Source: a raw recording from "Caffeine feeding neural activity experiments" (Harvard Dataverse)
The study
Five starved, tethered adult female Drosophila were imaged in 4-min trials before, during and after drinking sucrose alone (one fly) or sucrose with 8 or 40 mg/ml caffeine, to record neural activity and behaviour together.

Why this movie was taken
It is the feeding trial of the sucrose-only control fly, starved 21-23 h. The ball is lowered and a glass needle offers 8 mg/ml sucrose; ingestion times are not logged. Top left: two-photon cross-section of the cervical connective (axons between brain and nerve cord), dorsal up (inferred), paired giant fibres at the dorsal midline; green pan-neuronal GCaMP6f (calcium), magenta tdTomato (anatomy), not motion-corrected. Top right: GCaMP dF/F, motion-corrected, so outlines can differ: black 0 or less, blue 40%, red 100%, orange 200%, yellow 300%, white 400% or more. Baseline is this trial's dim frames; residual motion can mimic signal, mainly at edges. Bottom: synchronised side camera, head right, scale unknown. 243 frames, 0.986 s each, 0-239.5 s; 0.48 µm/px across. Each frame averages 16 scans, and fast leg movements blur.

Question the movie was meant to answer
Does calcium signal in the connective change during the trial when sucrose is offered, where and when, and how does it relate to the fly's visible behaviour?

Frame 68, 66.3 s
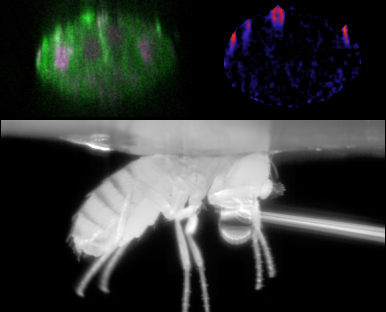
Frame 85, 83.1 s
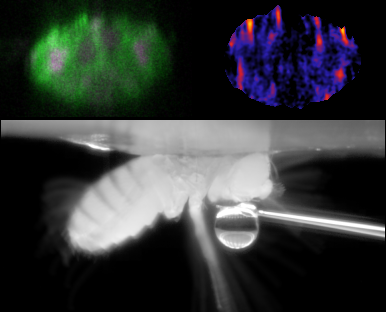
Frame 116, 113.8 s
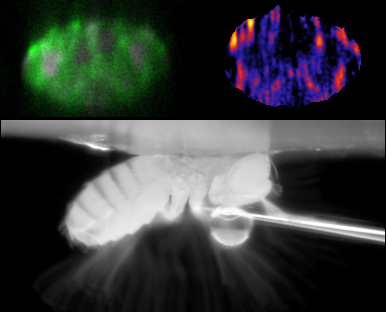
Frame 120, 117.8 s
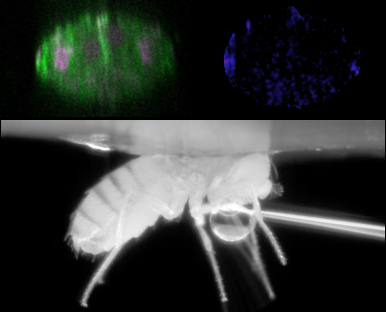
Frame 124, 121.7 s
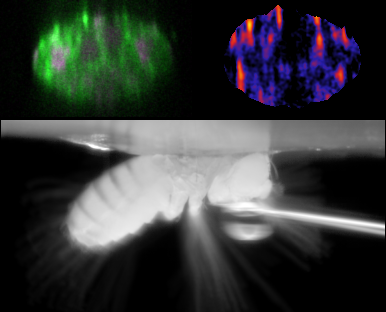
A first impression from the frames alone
A dorsal pair of axon groups fires almost alone as the fly comes to rest. Seen: as the legs settle and other axons fade, these two columns climb to nearly 300% and over 200% dF/F at 95-96 s, then sink to about 60% by 98 s with the fly still. Raw GCaMP brightens there while tdTomato stays steady, so real calcium is likely. Weaker versions occur at 66.3 and 79.2 s, and the 79.2 s event rises a second after the legs stop, which slow GCaMP6f decay cannot explain. Other stops (117.8, 126.7 s) lack it, so it is not a fixed part of stopping. Inference: it may report a posture change, a mouthpart or gut event, or an internal state that leg movement does not show. My earlier notes say a similar signal occurs in a later trial with no needle, so it need not be about sugar.

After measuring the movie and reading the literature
Two nerve-fibre groups flash at some stops
In one tethered fly, two neighbouring fibre groups in the neck nerve lit up for a few seconds as its legs fell still while nearly all other fibres went quiet, and a similar pattern appeared twice in one of two later recordings made without any sugar, though its link to stopping is unproven.

What did not hold comes first. The link between this signal and stopping was tested and is not significant: 3 of 4 events in this trial fall within a frame of a stillness onset (p=0.12), and 2 of 2 in a later trial (p=0.13). Only 3 distinct events accompany 30 such onsets. No axon could be identified, and no second fly could be matched.

The event itself is real. At 95-96 s, as flailing ends and the forelegs come to rest across the needle, two adjacent columns on one side of the dorsal midline rise from 0.2 to about 2.2 and 1.8 dF/F while the rest of the connective falls from 0.19 to 0.05. They then halve each second. After my own registration, raw GCaMP is about three times its quiet level, the brain is stable at the peak, and tdTomato is up 1.1-fold in one column and 1.4-fold in the other, a rise I cannot fully explain. Frame averaging could blur the timing within a second but would not readily make two sharp columns.

The pattern recurs at 79.2 s with the legs already still (patch correlation 0.98). It is weaker and mixed with flailing activity at 66.3 s, and broad in the last frame. In the same fly half an hour later, on a ball and with no needle, it appears twice, less cleanly; in the trial after that it does not appear. That is 1 of 2 testable later trials. Sugar is thus not required, and the columns are near silent while the fly appears to drink.

In this trial the flailing signal is centred between the two columns and follows the rest of the connective more closely than they do (r 0.84 against 0.36 and 0.38). This suggests partly different axons. It is not general: the same pixels do not show that split in the last trial, the columns are active in some flailing frames too, and I chose them after seeing the event.

What the signal means is untested. Foreleg settling accompanies several events, yet nothing visible changes at 79.2 s and most landings have none. Hidden movement or preparation for the next action remains open. Other axons also fire alone at rest.

The nearest paper I opened reports a few rest-encoding descending neurons close to the giant fibres (PMC9605690); another reports ascending neurons recruited at only some halts (PMC11446846). What remains is a large, brief, unassigned example in one fly: 6 events in 2 of 3 trials.

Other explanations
1. Preparation for the next action, or unseen movement of neck, abdomen or mouthparts (about 30%). For: f81 comes one frame before legs move; 005 f46-47 precedes proboscis extension at f48. Against: after f98 no leg movement until f101. Not excluded at 1 s per frame.

2. Leftover calcium from flailing (about 15%). For: in the wide region no first quiet frame of 18 stops exceeds the preceding 3 frames, f98 included (1.43 after 1.54); the two columns are also active in some flailing frames (f77: L 1.03, R 0.75); f68 fits partly. Against: f81 rises from 0.21 to 1.02 with legs still, and at f97-98 the columns rise while the rest falls.

3. Taste, drinking or proboscis extension (about 10%). For: f243 has the proboscis out, and 005 f48 shows extension. Against: 005 has no needle; columns at or below 0.16 while the fly appears to drink at 150-155 s. PE-ANs ramp over extension trains, unlike this.

4. Motion, focus, registration or averaging artefact (about 10%). For: dorsal edge position; tdTomato 1.37x in L. Against: raw GCaMP about 3x, stable brain at the peak, sharp two-column shape recurring in place.

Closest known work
Nearest: PMC9605690 (Aymanns 2022; opened, passages). Descending-neuron population imaging in the same connective; a very small fraction encode resting, located medially close to the giant fibres and at the lateral extremities. Same: place and link to non-movement. Different: a resting code across bouts, descending neurons only. Left as new: a large transient of a few seconds in two neighbouring columns at a few pauses of one fly, unassigned.

PMC11446846 (context-specific halting, 2024; opened, passages). BRK ascending neurons are recruited only in a subset of halts, with grooming or ball-pushing. Same: some halts, not all. Different: imaged in a VNC region, identified line; position in the connective not matched.

PMC10076225 (Chen 2023; opened, passages). Ascending neurons encoding resting, foreleg behaviours and proboscis extension, in sparse lines; PE-ANs ramp over trains.

PMC6197219 (Chen 2018; opened, passages). Pan-neuronal connective imaging and MAN/MDN recordings; no such event in the passages read.

PMC9411199 (source; opened, passages). Connective-wide caffeine waves that begin dorsomedially.

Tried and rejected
- Coupling to stops: tested, not significant; 3 of 4 events in main, 2 of 2 in 005, 0 events in 007. Stillness thresholds were loose and mine; in 005 "still" was simply the sharpest quarter of frames.
- Two separate signals as a general rule: not supported. In main, C follows the rest of the connective (r 0.84) more than L and R (0.36, 0.38). In 005 it is L 0.54, C 0.65, R 0.20; in 007 L 0.72, C 0.29, R -0.20. Fixed pixel positions may be misplaced in 005 and 007, but as measured the split holds only in main. Columns and template were also chosen after seeing the event, and the 0.78 cut after seeing the scores; one more 005 frame (f129) sits at 0.78.
- Solo firing unique to this site: rejected; two left lateral peaks have 7 and 5 quiet frames above 0.8, the dorsal peak 3.
- Summed dorsal events in 007 as repeats: rejected, different profile.
- Drinking as driver: not supported at 150-155 s.
- Forelegs landing as a fixed trigger: not supported.
- Averaging: each frame averages 16 scans with 3x3 binning and smoothing. This can merge the end of flailing with the start of stillness, so onset order within a second is unknown; it cannot readily create two sharp columns present in raw green. Display saturation and trial-based F0 affect size, not presence.

